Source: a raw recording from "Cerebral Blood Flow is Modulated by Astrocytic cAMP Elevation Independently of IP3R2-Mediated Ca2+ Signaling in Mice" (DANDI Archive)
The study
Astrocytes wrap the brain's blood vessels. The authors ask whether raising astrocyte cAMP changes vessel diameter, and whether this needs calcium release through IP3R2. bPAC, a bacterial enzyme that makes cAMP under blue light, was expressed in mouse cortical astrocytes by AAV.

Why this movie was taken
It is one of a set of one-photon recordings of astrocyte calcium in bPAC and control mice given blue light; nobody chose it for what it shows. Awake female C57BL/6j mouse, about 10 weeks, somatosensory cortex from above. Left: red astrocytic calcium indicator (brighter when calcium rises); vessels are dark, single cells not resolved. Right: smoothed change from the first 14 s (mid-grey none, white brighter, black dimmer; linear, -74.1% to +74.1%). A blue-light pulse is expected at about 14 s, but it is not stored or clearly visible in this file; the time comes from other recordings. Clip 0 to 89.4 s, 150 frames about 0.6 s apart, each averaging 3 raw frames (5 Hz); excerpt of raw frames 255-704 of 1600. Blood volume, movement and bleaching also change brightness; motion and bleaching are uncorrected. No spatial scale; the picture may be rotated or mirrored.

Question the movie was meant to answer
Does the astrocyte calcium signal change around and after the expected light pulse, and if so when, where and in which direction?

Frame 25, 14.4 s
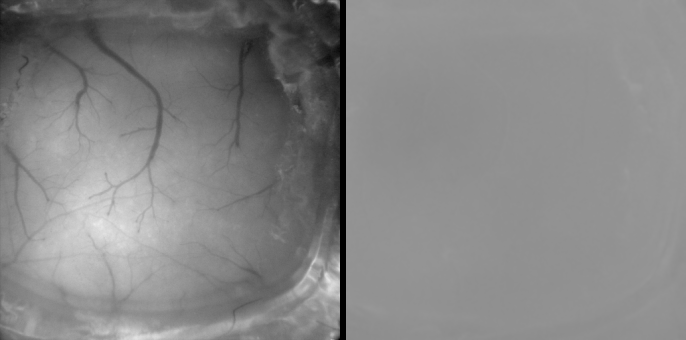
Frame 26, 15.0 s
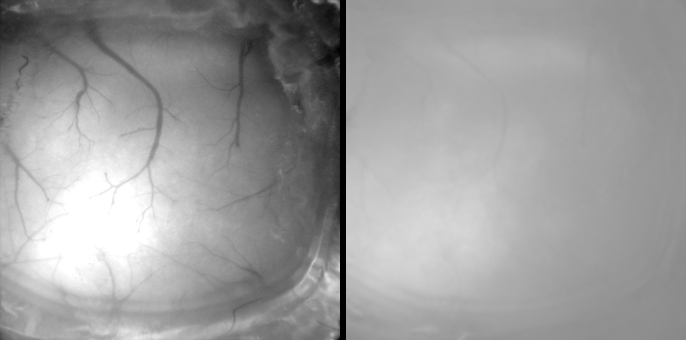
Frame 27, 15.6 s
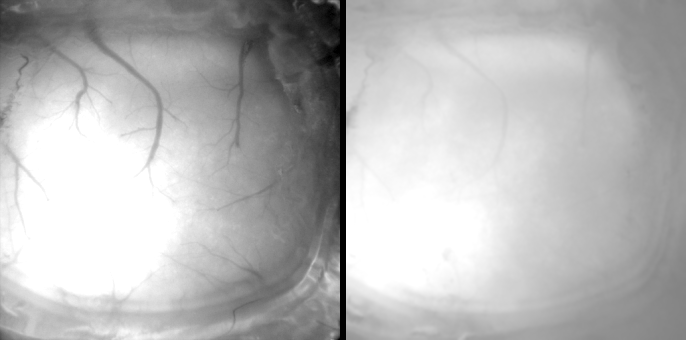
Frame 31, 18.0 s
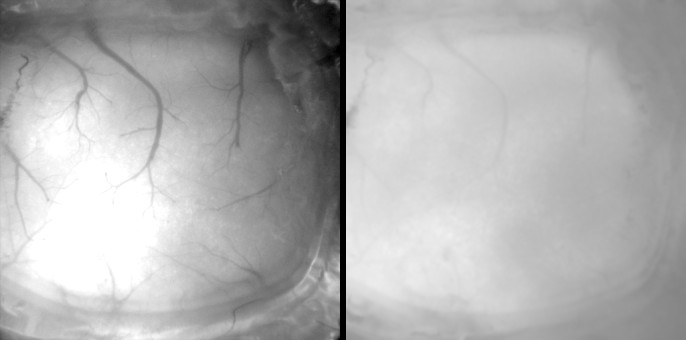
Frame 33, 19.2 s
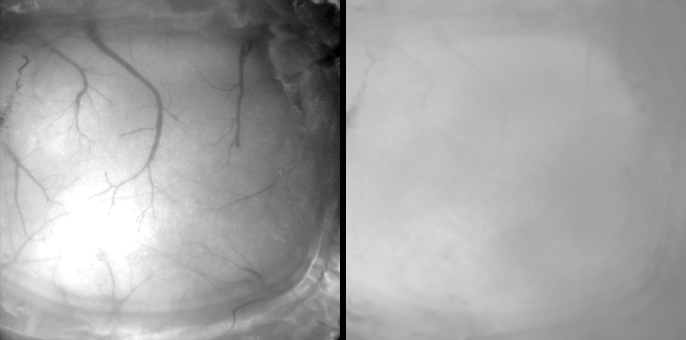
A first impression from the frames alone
The calcium signal collapses while bPAC-made cAMP should still be high. Seen: the signal rises within about a second of the light, peaks near 16.2 s, and loses most of its height by about 22 s before a low tail. Established (cited in the notes): bPAC activity decays over about 10 s and downstream PKA activity lasts much longer. Inference: calcium may follow the onset of cAMP rather than its level, for example through store depletion, IP3-receptor inactivation, desensitisation to released ATP, or PKA feedback. Saturated or pH-affected indicator and incoming blood could also shape the decay.

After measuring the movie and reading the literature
Astrocyte calcium jumps, falls fast, then lingers
In all four recordings (three mice) where light switched on a cAMP-making enzyme in astrocytes, the calcium signal jumped within about two seconds and lost more than half its height in about six, but it left a raised remainder for tens of seconds and faded no faster than the animals' ordinary calcium events, so it does not simply collapse.

The test this claim most needs is missing: no movie shows cAMP. So whether calcium falls while cAMP is still high cannot be settled here.

What is seen is clear. In this mouse the astrocyte sheet goes from -1.7% at 13.8 s to 57.8% at 16.2 s, then 18.4% at 22.2 s. The first step is partly light leak, since bone brightens equally. Much of the peak is clipped on screen, but unclipped pixels, in both panels, show the same decay. Half of the rise is gone in 3.4 s, yet a quarter remains until 13.6 s and 17% at 40-45 s. 'Collapse' hides that tail. The response fills the window, strongest at lower left, not specially along the trunk.

The rise and fast fall occur in 4 of 4 bPAC movies, from three mice, and in 0 of 2 controls, where only the flash appears. That argues against startle and, if the controls carry the same sensor, against the blue-light brightening known for R-GECO1. Averaging 3 frames and smoothing the right panel cannot make it, though 0.6 s frames blur the onset. Uncorrected drift and the short excerpt leave the tail's end uncertain.

Is the fall unusually fast? The animals' own events say no. Measured to the pre-event level, the four evoked events halve in 2.65-4.27 s. Spontaneous ones have medians of 1.58 s (14 bPAC events) and 2.15 s (7 control events). Six seconds after peak, 4 of 4 evoked events keep 23-40%, and 20 of 20 spontaneous ones 17% or less. Only the fast part, floor removed, matches: 2.07-2.41 s against a median of 2.12 s. These comparisons are not size-matched. So no brake is needed, and the lingering part is what distinguishes the response. The floor at 24-34 s is raised by 8.7-23.6 points in bPAC movies, -2.6 and +1.2 in controls, but it is weak in 129.

For the first reader: bPAC's 10.1 s decay (oocyte assay) predicts 55% left at 6 s, more than seen. Against that, warm tissue may shorten cAMP, and 10% dimming by blood would close the gap in this movie (6% in 129). Pixel-wise, a uniform loss accounts for about 3-6 points; a proportional loss is not excluded. Desensitisation, store depletion and PKA feedback cannot be separated.

The source paper was not in the library; only its record was read. Nearest is PMC6981284: fast calcium beside slow cAMP in cortical astrocytes after noradrenaline. What remains is a modest directly-driven case, possibly already in the source paper.

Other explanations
1. A distinctive brake (first reader: store depletion, IP3-receptor inactivation, desensitisation, PKA feedback). For: 0.23-0.40 of the rise is left 6 s after peak in 4 of 4, below exp(-0.6)=0.55 from bPAC tau 10.1 s (PMC8522238). Against: 4 of 4 evoked events last longer than the median spontaneous event, so nothing shows early curtailment; mechanisms cannot be separated. About 20%.
2. Calcium follows cAMP, which itself falls faster here. The 10.1 s value is from an oocyte assay; warm tissue and phosphodiesterases could shorten cAMP (inference). Not testable without a cAMP trace. About 25%.
3. Incoming blood sharpens the decay. Across pixels, fall = 0.64 x peak + 4.8 in 128; intercepts 3.1-5.9 and r 0.96-0.99 in 4 of 4, so a uniform loss explains roughly 3-6 points. A loss proportional to the rise is not excluded. Correcting a 6% dimming raises the fraction left at 6 s in 128 to 0.45, and 10% to 0.55; in 129 6% already gives 0.57, so the gap to the bPAC expectation could vanish. Trunk depth rises after light (0.166 to 0.189), which may be more blood or brighter tissue around it. Contributor about 50%, sole cause under 10%.
4. Blue-light photoswitching (R-GECO1, half-lives 0.56 and 0.94 s; PMC3586699). 0 of 2 controls show it beyond about 2%, if they carry the same indicator at similar level. Under 3%.
5. Saturation or pH. Display clipping does not make the fall (unclipped pixels). Indicator saturation would slow the apparent fall. pH untested. Under 5%.
6. Startle by the light. 0 of 2 controls responded. Under 5%.
Rivals 1-3 can act together with the main account.

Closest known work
Nearest: PMC6981284 (opened passages). Cortical astrocytes in vivo: calcium is fast and short, cAMP slow and long after noradrenergic stimulation (after the first foot shock calcium peaks at 7.0 s, cAMP at 41.9 s). Same: astrocyte calcium does not follow sustained cAMP. Left as new: here an enzyme makes the cAMP directly and calcium follows with a fast part and a tail; this may already be in the unread source paper.
PMC8522238 (opened passages): bPAC activity tau 10.1 s; cAMP-gated currents in neurons with 10 s half-time. Same enzyme, no astrocytes or calcium.
PMC5544736 (opened passages): Pink Flamindo with bPAC in HeLa cells; forskolin/IBMX in cortical astrocytes. No astrocyte calcium.
PMC13355343 (opened passages): isoprenaline raises cAMP in olfactory-bulb astrocytes without calcium signals, the opposite case.
PMC10487464 (opened passages): light-driven Gq calcium in cortical astrocytes; different pathway.
PMC3586699 (opened passages): blue-light artefact of R-GECO1.
PMC12554215 (opened, search words gave no match): red-light cyclase in cortical astrocytes; calcium not established from what I read.
PMC13360413 (opened passages): cAMP sensor usable with bPAC and calcium imaging.

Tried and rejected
First trunk-width measurement sat at the edge of its search range and was discarded; redone in a check. Left-panel values at the peak rejected for kinetics where clipped. One exponential over the whole trace fits much worse than two. Two-component fits of 053, 120 and 129 hit the offset bound, so their slow constants are not used. My first reading, that the evoked fall simply equals spontaneous falls, was narrowed after a check: it holds for the fast part only, and to the pre-event level evoked events are slower. Refractoriness not inferred from the smaller response in 129 (32.0 against 55.3, same mouse): order and interval are unknown and a spontaneous event preceded the pulse at 12 s. 'Collapse' rejected because of the tail.

